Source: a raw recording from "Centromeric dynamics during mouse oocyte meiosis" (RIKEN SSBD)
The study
The collection holds confocal time-lapses of mouse oocytes in meiosis, on SUMO, PIAS ligases, Sgo2 and PP2A at centromeres, and on centromeric cohesion. Rec8 is a meiotic cohesin subunit that the protease separase can cut.

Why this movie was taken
It is one of several recordings of oocytes expressing mEGFP-Rec8f-mCherry-CENP-C, a fusion placed at kinetochores whose two tags are joined by what is, by its name, a cleavable Rec8 fragment. Other recordings use a non-cleavable version (nc). If the linker were cut, the two tags could separate. Left: fluorescence, maximum projection of 5 planes 3.9 µm apart; green mEGFP, magenta mCherry, probably both on this fusion (the archive's colour key seems copied from another set), so overlap looks white. Right: transmitted light, middle plane only. 0.138 µm per pixel, field 35 µm. 270 frames about 2.01 min apart, 0 to 539.9 min; the stage at time 0 is not recorded. One frame is missing and black. Whole-field jumps are probably re-centring. Images are smoothed, gamma 0.8, with fixed contrast per channel; bleaching is uncorrected, and signal between or outside the planes may be missed.

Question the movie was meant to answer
Do the green and magenta signals at kinetochores change relative to each other during meiosis, and if so when?

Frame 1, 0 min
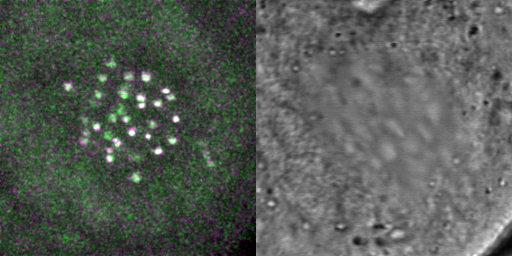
This is a mouse oocyte late in meiosis I, in prometaphase or at metaphase with its spindle seen tilted or nearly end-on. About 30 kinetochores form a single group about 16 µm across and are not split into two sets; a plate viewed face-on would look scattered like this, so one frame cannot separate the two stages. In transmitted light this zone is smooth and cleared of granules, with no nuclear envelope or nucleolus visible. It holds pale elongated bodies, probably chromosomes, and the spindle probably keeps organelles out. A faint streak lies between the group and the nearby cortex. It is too diffuse to read as a kinetochore pair, so it may be spindle-pole material or debris.

In mouse meiosis I, 20 bivalents should carry 40 kinetochores, each a fused sister pair; some are probably overlapping or missed between planes. Rec8 cohesin along the arms holds each bivalent together. At anaphase I separase is freed to cut it, while Sgo2–PP2A keeps centromeric Rec8 dephosphorylated and so protected until meiosis II.

The fusion puts a Rec8 fragment between mEGFP and CENP-C-anchored mCherry. Cutting should release mEGFP and leave mCherry at the kinetochore, so their ratio reports local separase activity. Most kinetochores now carry both tags, consistent with an intact linker. The ratio already differs between spots, perhaps from depth or noise, so only a change shared by most kinetochores would indicate cleavage.

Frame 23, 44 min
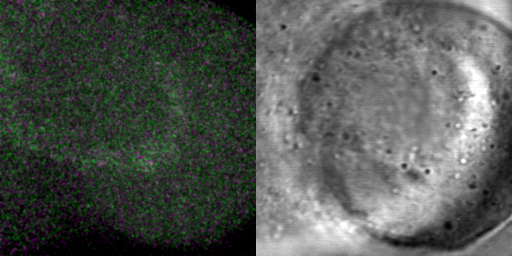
The oocyte goes through anaphase I, and the two tags change with it almost at once. Through 24 min kinetochores stay in one group and most carry both tags. At 26 min a few run ahead of the group, still with both. By 28 min there are two sets, one nearer the cortex and one deeper, and kinetochores in both have shifted toward mCherry. The mEGFP:mCherry ratio falls to about 0.7 of its starting value at 28 min and 0.6 by 34 min, through loss of mEGFP while mCherry holds steady. A step this abrupt fits separase cutting the linker and freeing mEGFP. In an oocyte filmed the same day with the non-cleavable linker, homologues separate with no such drop, which argues against focus, bleaching or anaphase movement as the cause. Another two-tag separase sensor in mouse oocytes also turns from both tags to mCherry when cut (PMC12017502).

Homologues probably separate because the same separase cuts arm Rec8. The cortical set is compact by 36 min as the cortex bulges beside it, and by 44 min a large rounded protrusion, probably the first polar body, is forming. No kinetochores are visible then, probably because they lie outside the imaged planes or field.

Until anaphase, a diffuse streak about 5 µm long lies between the group and the cortex, on the line along which the sets then part, so it is probably spindle-pole signal.

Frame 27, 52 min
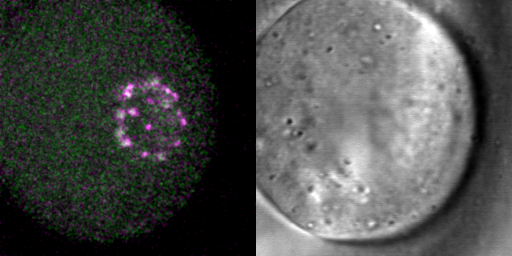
One set of separated chromosomes returns to view between 46 and 48 min, and its kinetochores are arranged as a ring, so the set is now probably seen end-on, down the spindle axis. The ring is 9–10 µm across, has about 20 spots with a few inside, and hardly changes size to 52 min. That count fits the 20 sister pairs expected in one set after anaphase I, which supports the idea that the set was out of view at 44 min, not lost. Mouse oocytes are known to hold chromosomes in a ring around spindle microtubules; whether this spindle turned or the whole cell rolled is unclear.

The loss of mEGFP has gone further. The mEGFP:mCherry ratio is now a little under half its starting value at 50–52 min, lower than at 34 min, while mCherry at the kinetochores has not fallen. Cleavage therefore probably continued for some minutes after the homologues parted, with CENP-C staying put. The true loss may be larger, because many mCherry spots are at the display limit. A few kinetochores keep some mEGFP, perhaps on uncut linkers, or owing to depth and noise.

The other set is not visible. The rounded body holding this ring exceeds 30 µm. It is probably the first polar body, though unusually large; it is not yet outlined all round within the field.

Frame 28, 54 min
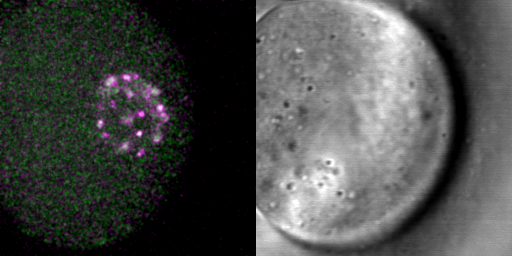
The separated set holds its ring, and nothing in these two minutes suggests that its chromosomes are moving apart or that the cell is reshaping. The ring and the nearby cortex shift together by nearly 3 µm, so this is drift or re-centring of the whole cell rather than transport of the set through the cytoplasm. The ring stays about 9–11 µm across, probably because spindle microtubules still hold the chromosomes around their bundle.

A few more kinetochores now appear inside the ring. They may be shuffling inward, but a slight tilt of the set or a change of focus would look the same, so this needs to persist before it means anything.

Most kinetochores remain richer in mCherry, while several still carry clear mEGFP, and which ones look mixed varies between frames. That shows no second shared step of cleavage and no clear recovery of intact fusion. The partner set is still not visible.

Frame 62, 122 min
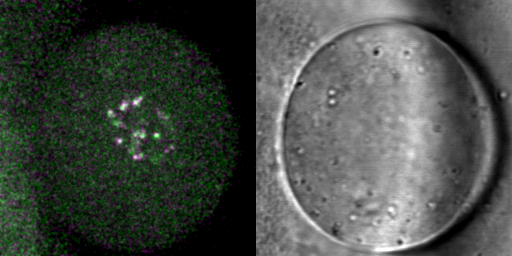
The separated chromosome set keeps its kinetochores, while mEGFP returns relative to mCherry. At 66–76 min the set appears as a band about 10 µm long and by 88 min it reopens as an oval, as a flat ring would if it tilted. By 100–122 min it is less regular, with fewer clear spots, through loosening or loss from the imaged planes.

The mEGFP:mCherry ratio climbs from about half its starting value at 54 min to 0.6 at 76 min, about 0.75 at 96–100 min and close to its starting value by 108–112 min, far more slowly than it fell. Two changes make up the rise. Kinetochore mEGFP first grows by roughly half, by 72–80 min, while mCherry stays high; then mCherry falls to about half by 122 min. The early gain of mEGFP cannot come from mCherry bleaching, and the non-cleavable fusion drifts by less than a fifth over nine hours of similar imaging, so selective bleaching is a weak explanation. New intact fusion is probably loading with separase shut off, while cut, mCherry-only fusion leaves the kinetochore. Changes in depth could still contribute.

The body is now outlined as a complete cell about 30 µm wide, beside other, more fluorescent cytoplasm that is probably the oocyte. This supports an unusually large first polar body.

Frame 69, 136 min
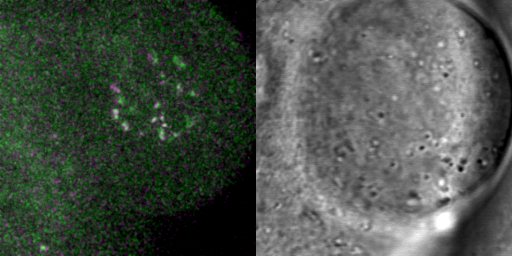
The chromosome set in the presumed polar body stays together but loosens. Its kinetochores form a recognisable ring again by 124–128 min, with roughly 20 spots, so the gaps at 122 min were mostly kinetochores outside the imaged planes rather than lost ones. The set then widens from about 9–10 µm to 11–12 µm by 132–136 min, in both directions, which a tilt alone would not easily produce. The spindle is probably relaxing its hold on the chromosomes, though flattening of the body or a depth change could contribute.

mCherry-rich, mixed and mEGFP-rich kinetochores now coexist, with no shared switch. That weakly supports slow, uneven reloading of intact fusion after separase shut-off, and argues against a second round of cleavage.

A few faint spots appear intermittently in the neighbouring, larger cytoplasm from 126 min, and one mEGFP-rich spot is clear at 136 min, about 25 µm from this set. These may be kinetochores of the missing oocyte set entering view, but too few are visible to judge their arrangement or cleavage state.

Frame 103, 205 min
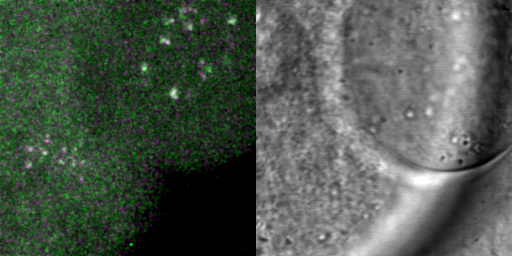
Chromosomes are now visible on both sides of the division. In the larger cytoplasm, the few spots present at 183–193 min become about 10–12 kinetochores by 205 min, in a patch about 8 by 6 µm and some 23 µm from the other set. This is probably the missing oocyte set coming into view, perhaps on a meiosis II spindle, though it is too incomplete to call a metaphase plate.

The presumed polar body has a smooth, round outline about 30 µm across at 159 min, supporting completed cytokinesis. Its kinetochores spread to about 13–14 by 12 µm by 149–159 min, then settle as an oval about 14 by 10 µm at 166–199 min, so the loosening persists without separation into two groups. Some spots look paired, perhaps sister kinetochores resolving or neighbours overlapping.

Polar-body kinetochores have both tags back at about their starting ratio. The oocyte's dimmer ones average roughly a fifth lower in mEGFP:mCherry, so their recovery may lag, though stronger cytoplasmic haze there could bias this. mEGFP's persistence after its return favours reloading with separase off; neither set shows a second shared mEGFP loss.

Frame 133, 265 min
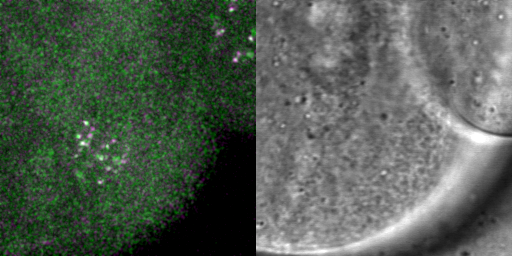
The oocyte now holds its chromosomes in one compact group, as expected in a meiosis II arrest. Its kinetochores rise from about 10–12 to roughly 15–20, probably because more enter the imaged planes, and the group stays about 6–8 µm across. It appears as a narrow band at 245 min, a filled rosette at 255 min and an oblong at 265 min, so a plate tilting on its spindle is likelier than rearrangement. A smooth, faintly streaked zone around it at 245 min suggests a spindle excluding organelles. Sisters never form two groups, consistent with cohesion still holding; in mouse eggs, Emi2 normally keeps APC/C, and thus separase, off.

Oocyte kinetochores reach about the starting mEGFP:mCherry ratio by 226–245 min and hold it, with frame-to-frame flicker. This fits mEGFP reloading here too, with no second shared loss.

The polar-body kinetochores stay loosely spread, over about 15 by 9 µm, and largely keep the same pattern from 205 to 249 min. At 124–160 min the pattern became unrecognisable within about 10 min, so whatever was rearranging these chromosomes has slowed or stopped, while the cytoplasm still looks smooth. By 265 min most lie outside the field after the whole cell shifts, so their disappearance is not a biological loss.

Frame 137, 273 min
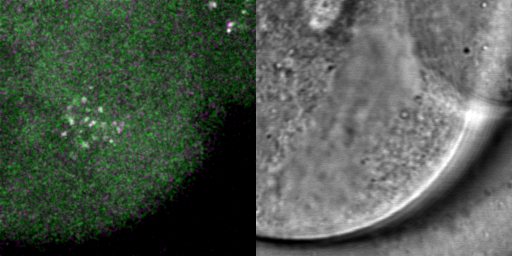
The oocyte still keeps its chromosomes together, as a meiosis II arrest predicts. Its roughly 15–20 visible kinetochores form one group about 8–10 µm at its widest, and sister chromatids do not part into two sets. The group is oblong at 265 min, a wider band at 267–271 min and rounder by 273 min. Such fast reversals fit small tilts or focus shifts of a spindle-held set, perhaps with some kinetochore jostling, better than real spreading.

A smooth, granule-poor zone, clearest at 267 and 273 min, surrounds the set and extends toward the polar-body contact. It is roughly 20 µm long, a plausible size for a meiosis II spindle excluding organelles, but tubulin is unlabelled and its visibility varies with focus.

Most oocyte kinetochores carry both tags or flicker between them, with no sustained shared mEGFP loss, consistent with separase staying off. The few polar-body kinetochores still in view are also mixed; too few remain to judge that set.

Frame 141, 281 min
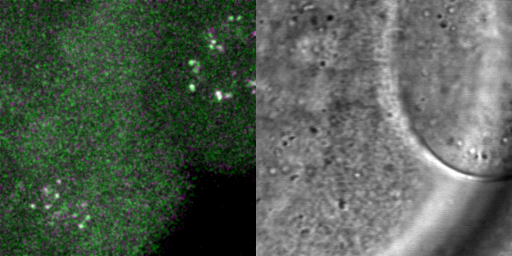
The oocyte keeps its meiosis II chromosomes in one group, and nothing suggests that sister chromatids are parting. Its kinetochores form a band at 275 min, a sparse arc at 277 min and an oblong about 10 µm long with some 15 spots at 279 min. Only about 10–12 remain at 281 min, when the oocyte edge blurs and the polar-body boundary sharpens, so a focus change probably hides the others. The smooth zone, clear at 277 min, disappears then too, so its loss is not evidence that the spindle has disassembled.

The polar-body set returns by 281 min as the whole cell shifts, with about a dozen kinetochores still loosely scattered. Several sit in pairs about 1 µm apart, as partly resolved sisters might, though neighbouring chromosomes could look the same.

Most polar-body kinetochores carry both tags and several are mEGFP-rich, so intact fusion persists there long after anaphase I. Oocyte kinetochores remain dim and mixed. Neither set shows a second shared mEGFP loss, consistent with low separase activity in both cells.

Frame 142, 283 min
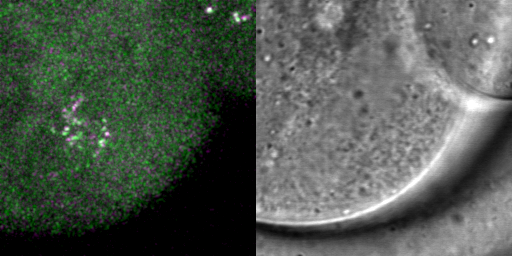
The oocyte still holds its meiosis II chromosomes as one group, and their apparent loss at 281 min is reversed within two minutes. About 18–20 kinetochores are now visible across roughly 8 µm, while the oocyte edge sharpens and the smooth, granule-poor zone reappears around them. This supports a focus change, not chromosome loss or spindle disassembly. Both chromosome sets and the cell boundary move together by about 11 µm, so the whole pair of cells shifted and the oocyte chromosomes were not transported.

The oocyte kinetochores form an open horseshoe, with about five spots across a gap from the rest. Anaphase should give two matched sets, so this unequal split is more likely a tilted or incompletely sampled ring or plate.

mCherry-rich, mEGFP-rich and mixed oocyte kinetochores lie side by side, without a shared mEGFP loss, so separase is probably still restrained. The few polar-body kinetochores left in view mostly carry both tags.

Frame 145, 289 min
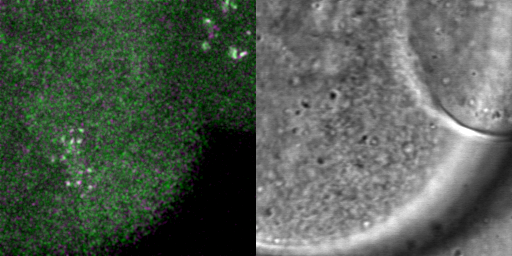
The oocyte still holds its meiosis II chromosomes as one group, consistent with continued arrest. The gap in the 283 min horseshoe largely closes by 285 min, which supports a tilted or incompletely sampled plate over anaphase. By 287 min about 15 visible kinetochores form a band roughly 8 µm long. This band lies across the middle of the smooth, granule-poor zone, which then reaches almost to the polar-body contact, much as a metaphase plate would cross a spindle.

At 289 min about a dozen fainter spots remain, several slightly apart from the rest. The zone disappears as the oocyte edge blurs and the polar-body boundary sharpens, so this repeats the earlier focus change and shows neither sister separation nor spindle disassembly.

Oocyte kinetochores stay mixed, without a shared mEGFP loss. More polar-body kinetochores come into view, brighter and mostly carrying both tags, so separase probably remains restrained in both cells.

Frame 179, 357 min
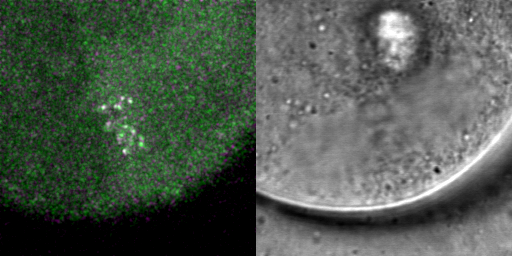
The oocyte keeps its chromosomes on what now looks like a bipolar meiosis II spindle. From 311 min the granule-poor zone has two smooth lobes, with the kinetochores between them, as a metaphase plate would lie. The zone spans roughly 25–30 µm, so the earlier 20 µm probably missed part of it. It runs roughly parallel to the cortex, with granules between, as is usual in arrested mouse eggs.

Some 15–25 kinetochores are visible in most frames, changing from a broad rosette at 301 min to a band about 7–9 µm long at 357 min. The band has a gap, but its unequal clusters are offset along the plate rather than toward the poles, so sister separation is unlikely; tilt or jostling fits better.

Most oocyte kinetochores carry both tags in shifting proportions, averaging close to the ratio before anaphase I, consistent with restrained separase. Polar-body kinetochores also carry both at 301 min. That cell's visible edge is still smooth inside at 341 min, the last time it is in the field. A refractile body about 8 µm long, without kinetochore signal, lies beside the spindle. Similar bodies sit in other oocytes of this collection, so it may be a common inclusion or an oil drop from injection rather than a sign of damage.

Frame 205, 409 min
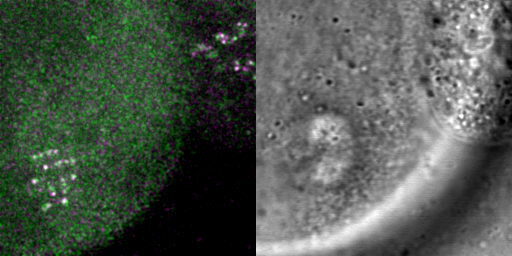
The oocyte still holds its meiosis II chromosomes as one group, consistent with continued arrest. Roughly 15–20 kinetochores stay within about 8–10 µm, as a loose oval at 365–375 min, a narrow band at 383 min, and two short rows above a scattered cluster at 409 min. These reversals fit tilt or jostling better than sister separation. mCherry-rich, mEGFP-rich and mixed kinetochores coexist, without a sustained shared mEGFP loss.

Between 383 and 391 min, the refractile body goes from about 10 to 5 µm from the chromosomes in projection and then stays within about 5 µm. The oocyte may have rolled, or the body or spindle may have moved. The smooth zone remains at 401 min; its loss at 409 min, as the oocyte edge blurs, is probably focus.

The polar body returns from 405 min coarsely granular, with little cytoplasmic mEGFP, whereas it was still smooth when last seen at 341 min. It has probably begun to degenerate within that hour, perhaps leaking soluble mEGFP. Its roughly ten visible kinetochores look more mCherry-rich at 409 min than at 301 min; loss of the mEGFP haze, renewed cleavage, depth or noise could each shift the ratio.

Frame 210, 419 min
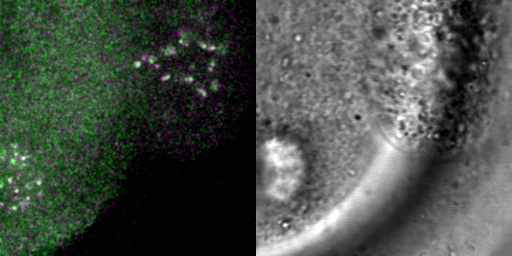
The oocyte still holds its meiosis II chromosomes in one group. Some 15–20 kinetochores stay within about 8 µm, loosely clustered at 411–415 min, with no parting into two matched sets. By 419 min the group's edge lies outside the field after both cells shift together. Its kinetochores remain mixed, with no shared mEGFP loss.

The refractile body approaches the chromosomes in projection, from about 3–4 µm away at 409 min to about 2 µm by 415 min, and then partly overlaps them. It may lie above or below the spindle while the oocyte rolls, or local flow may be carrying it; overlap does not show contact.

The polar-body set comes fully into view, with about 18 kinetochores in an open loop about 12 by 8 µm, some paired. Most carry both tags, mEGFP clearly included, so the mCherry-rich look at 409 min was probably noise or partial sampling, and renewed cleavage is unlikely. Its granular, mEGFP-poor cytoplasm persists, so degeneration remains possible, but its kinetochores keep the fusion.

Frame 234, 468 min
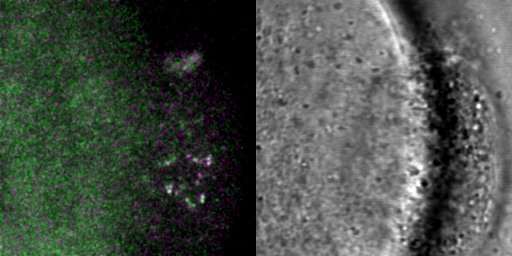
The polar-body chromosomes are almost fixed in place. From 419 to 460 min about 15–18 kinetochores keep the same wedge-shaped open loop, many in close pairs like partly resolved sisters, and shift only as a group with the whole cell. No active spindle appears to be rearranging them. Their pattern was already nearly stable at 205–249 min, in smooth cytoplasm, so the loss of movement probably came before the granular, mEGFP-poor state seen now and is not simply caused by it. By 468 min only about ten spots remain and the arm nearest the oocyte is missing, but the oocyte edge sharpens then, so a focus change is likelier than chromosome loss. Most still carry both tags, with no shared mEGFP loss.

A diffuse patch about 5 µm long, carrying both signals, appears from 436 min at the polar-body margin and moves with it. Lacking discrete spots, it may be a cell fragment, autofluorescent debris or leftover spindle-pole material; faint patches also lie beside the chromosomes in meiosis II oocytes carrying the non-cleavable fusion, where they may mark poles.

The oocyte set leaves the field by 436 min, so its arrest cannot be followed here.

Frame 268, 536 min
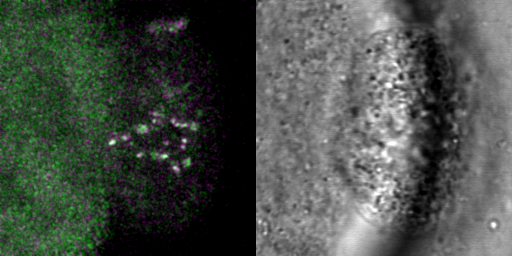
The polar-body chromosomes are still locked in place, which strengthens the view that no active spindle is moving them. By 480 min about 18 kinetochores again form the open wedge, roughly 12 by 8 µm, and the arm nearest the oocyte is back, so its absence at 468 min was indeed focus. The wedge, apart from a partial dimming at 502 min, keeps its order of spots to 536 min, almost two hours after it came fully into view. Chromosomes held in stiff or failing cytoplasm would behave this way. The cell stays coarsely granular and mEGFP-poor but keeps a smooth outline, so it has not visibly broken up.

Most kinetochores carry both tags, with ratios that flicker from spot to spot. No shared mEGFP loss follows the one at 22–30 min, consistent with separase staying inactive here, though a failing cell might also have stopped turning over the fusion. The oocyte chromosomes remain outside the field, so their final state is unknown.

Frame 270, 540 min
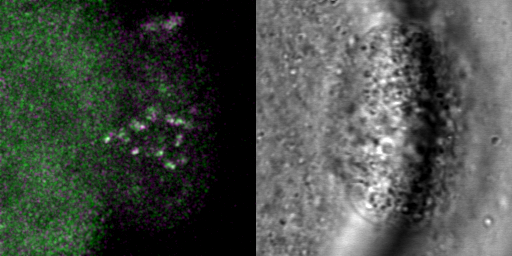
The polar-body chromosomes stay locked in place to the end of the recording. About 15 kinetochores keep the open wedge, moving less than 1 µm as a group together with the marginal fragment. Some spots dim or change at 538 min, but the wedge is recognisable again at 540 min, so this is sampling flicker. The cell keeps its smooth edge and granular, mEGFP-poor cytoplasm. A vacuole-like body about 2 µm across becomes sharp beside the chromosome region, probably by coming into focus rather than forming.

Most kinetochores still carry both tags, with no renewed mEGFP loss. Over the whole movie, the tags make one abrupt shared change, starting at anaphase I between 26 and 28 min and deepest at about 50 min, as expected if separase cuts the linker. mEGFP then returns gradually, by about 108–112 min, probably through new fusion loading and exchange with cut fusion. No second shared loss follows, although the oocyte set was last seen before 436 min. Oocytes with the non-cleavable linker go through the same division with no mEGFP loss and little later drift between the tags. This supports cleavage, and makes selective mCherry bleaching an unlikely cause of the return.

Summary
The oocyte divides its chromosomes once, then appears to arrest. At 0 min it is in late meiosis I, probably metaphase seen tilted, with about 30 visible kinetochores in a granule-poor spindle zone; most carry both mEGFP and mCherry. Cohesin holds each bivalent together until separase is freed. Between 26 and 28 min the kinetochores form two sets and lose mEGFP relative to mCherry, as expected if separase cuts the linker as well as arm Rec8. One set forms a ring of about 20 spots by 46–52 min, inside what is probably an unusually large first polar body. mEGFP returns there by about 108–112 min. The set loosens to about 13 by 12 µm by 149–159 min, then nearly stops rearranging by 205–249 min.

The oocyte set enters view by 205 min and stays as one group, flanked by two smooth lobes from 311 min, consistent with a meiosis II spindle under arrest. It leaves the field by 436 min. The polar body is still smooth at 341 min but coarsely granular from 405 min, and from 419 to 540 min its kinetochores keep a nearly fixed wedge.

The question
Yes, once, at anaphase I. The mEGFP:mCherry ratio is steady through 26 min, falls to about 0.7 of its starting value at 28 min and reaches a little under half at about 50 min, while mCherry holds. It then climbs to 0.6 at 76 min, about 0.75 at 96–100 min and near its starting value by 108–112 min. Two other oocytes with the cleavable linker show the same drop and recovery. Three with the non-cleavable linker show no drop through division, which supports separase cleavage as the cause. Neither set shows a second sustained loss while visible, but the oocyte set is largely unseen from 34 to 183 min and absent after about 436 min. Display clipping of bright mCherry spots means the drop may be underestimated; noise and sampling between planes limit single-kinetochore ratios. Meiosis II anaphase was not seen.

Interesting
1. mEGFP returns within about 60–80 min of its lowest or first loss. Kinetochore mEGFP rises by roughly half before mCherry fades, and the non-cleavable fusion shows little drift between tags, so bleaching is an unlikely cause. New intact fusion probably loads while separase is off, making the sensor reusable. Fairly confident of the ratio change, moderate in its cause. Test: block translation after anaphase, and photobleach one tag.

2. The polar-body chromosomes stop rearranging by 205–249 min, well before the cytoplasm turns granular (between 341 and 405 min). Loss of an active spindle may precede visible degeneration rather than follow it. Fairly confident of the order; the spindle itself is unlabelled, and the cell's dim mEGFP may partly reflect its thinness. Test: label tubulin and add membrane-integrity and caspase dyes.

3. The presumed polar body is about 30 µm across. The meiosis I spindle may have sat or stayed too far from the cortex; failed spindle migration after anaphase onset enlarges polar bodies, and 14% of mock-depleted oocytes made enlarged ones in one study (PMC6168559), so it need not reflect the fusion. Fairly confident of the size, less of the cause. Test: image whole oocytes with spindle and actin markers, alongside uninjected controls.

